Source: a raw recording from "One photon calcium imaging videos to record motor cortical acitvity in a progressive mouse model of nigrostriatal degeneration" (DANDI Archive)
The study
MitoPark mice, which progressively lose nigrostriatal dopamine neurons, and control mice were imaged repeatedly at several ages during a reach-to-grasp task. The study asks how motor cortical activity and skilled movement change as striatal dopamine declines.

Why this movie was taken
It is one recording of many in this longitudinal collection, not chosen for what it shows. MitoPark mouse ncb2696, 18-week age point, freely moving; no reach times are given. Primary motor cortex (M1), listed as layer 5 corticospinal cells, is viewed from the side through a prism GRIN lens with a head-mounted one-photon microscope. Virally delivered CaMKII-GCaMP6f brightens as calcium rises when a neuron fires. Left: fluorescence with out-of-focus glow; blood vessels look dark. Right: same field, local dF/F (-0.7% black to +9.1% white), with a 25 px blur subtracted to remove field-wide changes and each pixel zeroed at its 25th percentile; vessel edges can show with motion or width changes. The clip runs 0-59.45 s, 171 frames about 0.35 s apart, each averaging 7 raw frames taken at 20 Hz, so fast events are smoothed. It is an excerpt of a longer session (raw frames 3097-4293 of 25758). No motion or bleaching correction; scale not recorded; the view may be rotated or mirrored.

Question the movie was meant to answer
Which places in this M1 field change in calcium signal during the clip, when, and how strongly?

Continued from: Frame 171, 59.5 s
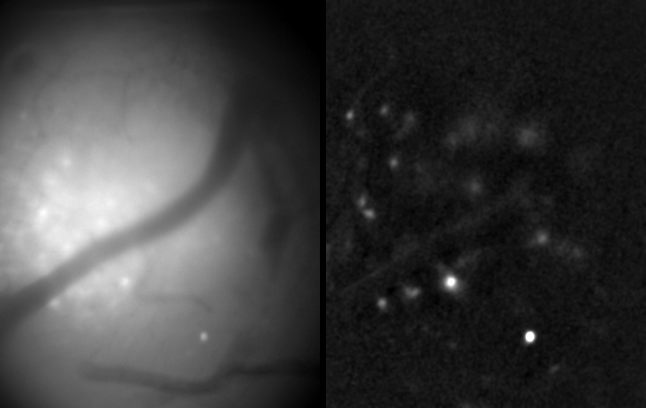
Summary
Layer 5 M1 neurons integrate thalamic, cortical and local inhibitory input. When they fire, calcium enters and GCaMP6f brightens, then fades as calcium is cleared. In this field, firing stayed sparse and staggered: of about 110 sources tracked, 3 to 22 stood above 1.5% at any moment. In the first 20 s mostly brief bouts succeeded one another, with one cell beyond the large vessel raised for most of that time, and activity was lowest at 18.5 s. A small group then rose in staggered order from 18.9 s. At 20.6 s two neurons in the brightly labelled tissue and a round cell across the large vessel started almost together. They held high calcium for seconds, and activity was densest at 25-30 s; these signals ran down between about 28 and 38 s. The neuron above the lower vessel went from below its baseline to bright by 34.6 s, and an edge cell first active at 4-11 s fired again near 38 s. Firing spread into modest bouts by 39.5 s, narrowed to a few strong ones at 42.0 s, and was low from 43.4 to about 46 s. The neuron above the lower vessel then fired strongly again to the end, joined by a cell with a curved streak. Thin streaks beside some firing somata (4.2, 7.0, 40.6, 54.6 s) were probably dendrites or other processes filling with calcium.

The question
The movie answers this partly. It clearly locates many compact, probably somatic sources on both sides of the large vessel, with approximate times. About ten reach 8% or more: cells at the edge and across the vessel (4.5-5.6 s), the cell beside a fine vessel (22.4 s), the dominant pair and the round cell (23-32 s), two around the large vessel (40-42 s), then the neuron above the lower vessel and the curved-streak cell (59.5 s). Most others are weaker (0.0, 42.0 s). Broad glows are probably neuropil or out-of-focus cells. Saturation, local background subtraction and self-set baselines prevent exact comparison of strength between cells; vessel-edge signals make some faint foci uncertain (11.2, 27.3, 59.5 s). Spike counts, behaviour and dopamine effects cannot be read from this clip. One control mouse's clip and this mouse's 14-week clip also show sparse, staggered firing, some bouts of many seconds, and vessel-edge flicker, so these features are not by themselves signs of dopamine loss.

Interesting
1. The neuron above the lower vessel was below its own baseline at 0-2 s and 25-32.5 s, but intensely bright at 10.1, 35.7, 47.2 and 59.5 s. It may switch between pauses and strong bouts. A neighbour beside that vessel peaked with it at 2.8, 10.1 and 17.8 s, then stayed silent through its later bouts, so any shared drive was temporary. I am fairly sure of the switching and unsure of its cause. Whole-session traces with local neuropil correction, then cell-targeted electrophysiology, could test it.

2. Some neurons held high calcium for seconds while close neighbours fired briefly or diverged. Many declines were smooth and nearly exponential, and their speed differed between cells. The edge cell fell with a time constant near 4 s in both of its bouts. This repeatability suggests that cell-specific calcium clearance, buffering or indicator level shapes the falls at least as much as tapering spikes; long GCaMP expression can itself distort calcium signals in cultured cortical neurons (PMC9699699). I am confident of the durations, not the mechanism. Paired voltage recordings and age-matched controls would help.

3. Vessel edges lit up repeatedly (7.3, 11.2, 21, 27.3, 59.5 s), with tissue shifts of only a few percent of a soma's width. At 19.6 and 21 s neurons started firing before the edges lit, and outside 20-31 s the number of active sources did not follow the shift. Body movement could both shift tissue and accompany motor cortical firing, or vessel width could change. My confidence in any link is low. Motion correction, an accelerometer, synchronized video and a calcium-insensitive reference channel could separate these.

